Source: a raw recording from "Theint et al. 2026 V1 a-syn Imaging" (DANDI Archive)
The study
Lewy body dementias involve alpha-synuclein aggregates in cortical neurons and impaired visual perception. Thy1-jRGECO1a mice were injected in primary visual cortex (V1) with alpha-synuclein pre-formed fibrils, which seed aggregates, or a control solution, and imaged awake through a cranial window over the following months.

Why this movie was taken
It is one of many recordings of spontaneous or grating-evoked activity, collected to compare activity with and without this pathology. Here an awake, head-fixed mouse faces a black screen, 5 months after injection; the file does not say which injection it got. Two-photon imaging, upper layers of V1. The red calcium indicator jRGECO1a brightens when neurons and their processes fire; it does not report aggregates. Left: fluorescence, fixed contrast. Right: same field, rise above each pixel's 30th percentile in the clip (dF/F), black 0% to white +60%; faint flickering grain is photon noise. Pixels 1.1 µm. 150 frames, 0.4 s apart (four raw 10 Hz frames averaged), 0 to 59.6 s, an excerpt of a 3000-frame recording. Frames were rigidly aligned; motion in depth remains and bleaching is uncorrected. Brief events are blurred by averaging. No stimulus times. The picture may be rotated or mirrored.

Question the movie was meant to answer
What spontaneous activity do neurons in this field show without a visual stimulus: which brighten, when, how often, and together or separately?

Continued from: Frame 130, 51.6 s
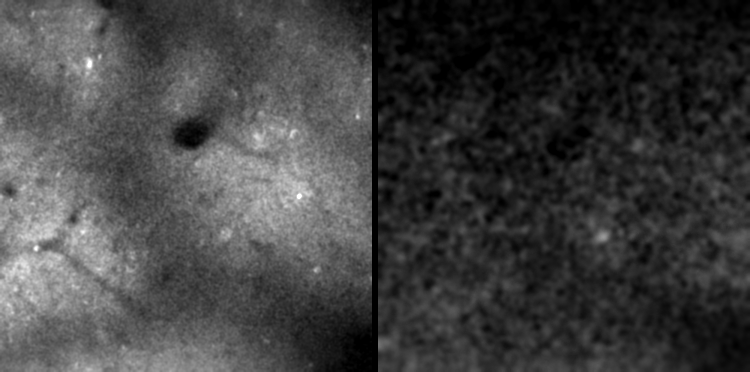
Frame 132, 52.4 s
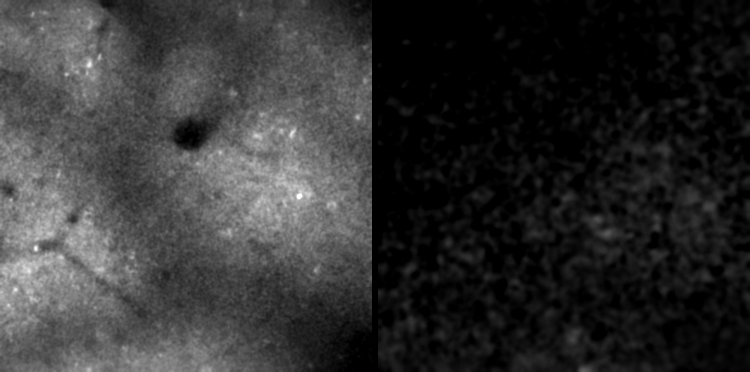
The diffuse rise subsides without becoming a strong shared event, leaving a few weak far-side neurons as its only likely somatic participants. By 52.0 s neuropil has dropped across the upper field but lingers beyond the large vessel. There, the faintly ring-shaped soma stays raised, and a cell beside the bright fixed spot brightens in the fluorescence itself, with weaker signals nearer the vessel and at the lower edge. Modest spiking under shared local input is plausible, and the ring-shaped soma's persistence as neuropil falls favours real firing.

By 52.4 s these cells have mostly faded and neuropil is low almost everywhere, with weak remnants on the far side and at the lower edge. Less synaptic drive and calcium clearance explain this without a depth shift, since the large vessel and fixed puncta are unchanged. The ring-shaped soma's outline blurs as its signal falls. The upper cluster shows its fixed spots because its main soma is near its lowest level, so that cell is most likely silent at 52.4 s.

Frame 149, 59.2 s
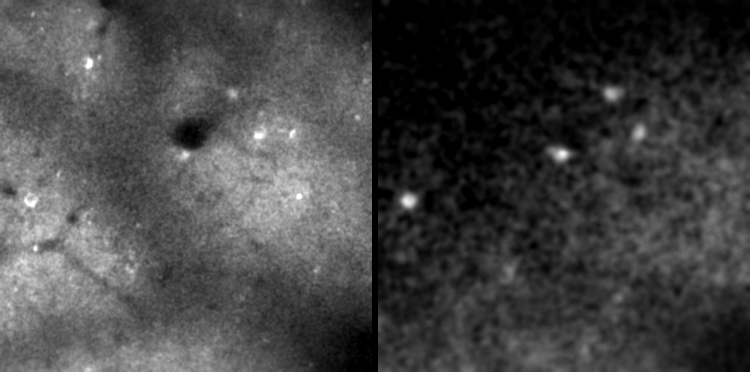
The patch passes through another deep silence, then neurons restart one by one and build to a small group. At 53.6 s even the neuropil grain is gone, as at 13.6 s, probably from low firing. A cell between the upper cluster and the branching vessels, the one with a tail at 10.8 s, stands out at 54.8 s and is stronger at 56.0 s, when the upper-cluster cell rises weakly. The elongated far-side element seen at 32.4 s, perhaps a dendrite or a soma with its process, peaks then too. It has faded by 56.8 s, when the far-side cell of the 8.4–11 s event is active.

At 57.6 s the upper-cluster cell and the soma between the large vessel and the far upper edge brighten together; the latter is joined by a far-side cell at 58.0 s and still fires at 59.2 s, when the far-side signal has moved to a neighbour, supporting separate neurons there. The vessel-side cell is bright from 58.4 s. The outer cell left of the branching vessels joins at 59.2 s as a clear ring, confirming a soma. These last three, vessel-side, outer and far-side neighbour, also fired together at 39.6 s, which suggests a recurring group under shared drive. Neuropil rises mainly on the far side, so it does not account for these signals.

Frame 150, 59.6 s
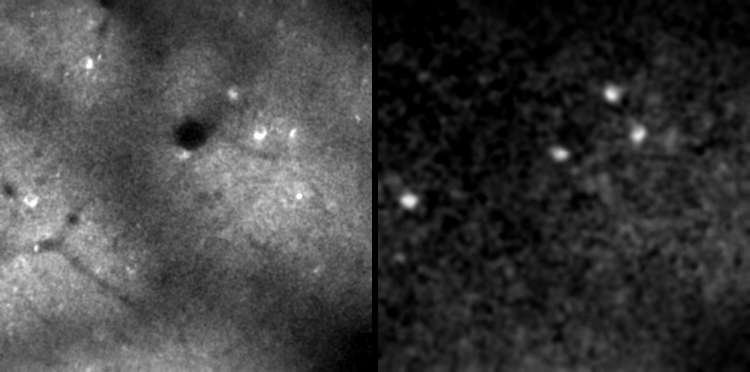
Four neurons keep firing together as the clip ends, while the far-side neuropil around two of them falls back toward baseline. The soma between the large vessel and the far upper edge and the nearby far-side cell both brighten further, suggesting added spikes. The outer cell left of the branching vessels holds steady, and the vessel-side cell weakens slightly, as expected if its spiking is slowing. A faint far-side spot nearer the lower edge weakens, and the upper-cluster cell, the main repeat responder, stays near baseline.

These somata hold or gain signal as neuropil falls, and the fixed puncta do not dim, so their firing is probably real and the drop reflects quieter axons and dendrites.

Over this minute, somata fire mostly in brief, staggered bouts. Broad co-activity is confined to the first 12 s; afterwards overlap is little more than chance, apart from a few cells that recur together. Nothing here distinguishes pathology from control.

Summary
Excitatory neurons in V1 of this awake mouse fire without a visual stimulus. Spikes let calcium in, jRGECO1a brightens, and the signal halves within 0.1–0.2 s of spiking ending in such mice (PMC6181368), so longer signals imply continued firing. Over the minute, most active somata stood out briefly, in changing groups, against neuropil that rose and fell.

The first 12 s held broad shared events, at 6.0 s and 8.4–11.6 s, with about two dozen elements active at 11.6 s; near silence followed at 12.4–13.6 s. Firing then became sparse. The upper-cluster cell burst almost alone (19.6–20.0 s) and in three bursts between 24.0 and 27.6 s. A vessel-side cell was intense at 33.6–35.2 s and 39.2–39.6 s, and far-side neurons at 39.6–42.4 s. After deep silence at 53.6 s, cells restarted singly, and four were strongly active together by 59.6 s.

Fixed bright puncta did not brighten or dim with the neuropil, so most diffuse swings are probably real activity rather than depth motion. The silence near 13 s is less certain, because the large vessel's section was then about 20% larger.

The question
The movie answers this in good part. About forty soma-sized elements brightened clearly and most did so more than once, usually for 0.4–1.2 s. The upper-cluster cell was active in almost half of the frames, in about twenty bouts, the longest about 5 s (5.6–10.4 s). The cell left of the branching vessels fired through most of 3.6–12.0 s, weakly near 29–32 s, and then fell silent; its outer neighbour, 25 µm away, is a different cell that fires from 17.2 s to the end. Neurons fired alone (upper-cluster cell, 19.6 and 50.8 s) and together. Co-activity in the first 12 s far exceeded chance; afterwards two or three cells were active at a time, close to chance. Some partners still recurred: the vessel-side cell, the outer cell and a far-side cell at 39.6 and 59.2 s. Spike rates remain uncertain because of 0.4 s averaging, display ceilings and a single minute. Pathology cannot be judged.

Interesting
1. The upper-cluster neuron is active far more often than its neighbours. In three other spontaneous recordings of this set, the busiest cell was active in under a third of frames. It could be intrinsically excitable or strongly driven. Fibril-seeded mice showed raised spontaneous activity and synchrony in somatosensory cortex (PMC8643497), but linking this cell to disease is only a guess. Extracting its trace from all 3000 frames, comparing injection groups and staining for aggregates would test this.

2. Somata and neuropil often diverge: cells stay bright as neuropil collapses (11.6, 34.8 s), and neuropil rises with few active somata (23.2, 47.6 s). Neuropil pools axons and dendrites of many neurons (PMC5519560), so it may report input from elsewhere or apical dendrites of deeper cells. Confidence is moderate; volumetric imaging with a calcium-insensitive reference label would help.

3. The large vessel's section grows by 10–20% from 10.8 to 13.6 s, as the strongest event ends, and is back to its usual size by 14.0 s. Activity- or movement-driven dilation is possible, since locomotion dilates cortical arteries in awake mice (PMC7556878); a brief depth shift could also do this. The change is fairly clear, its cause unknown. Recording running, pupil size and a vascular dye would separate these.

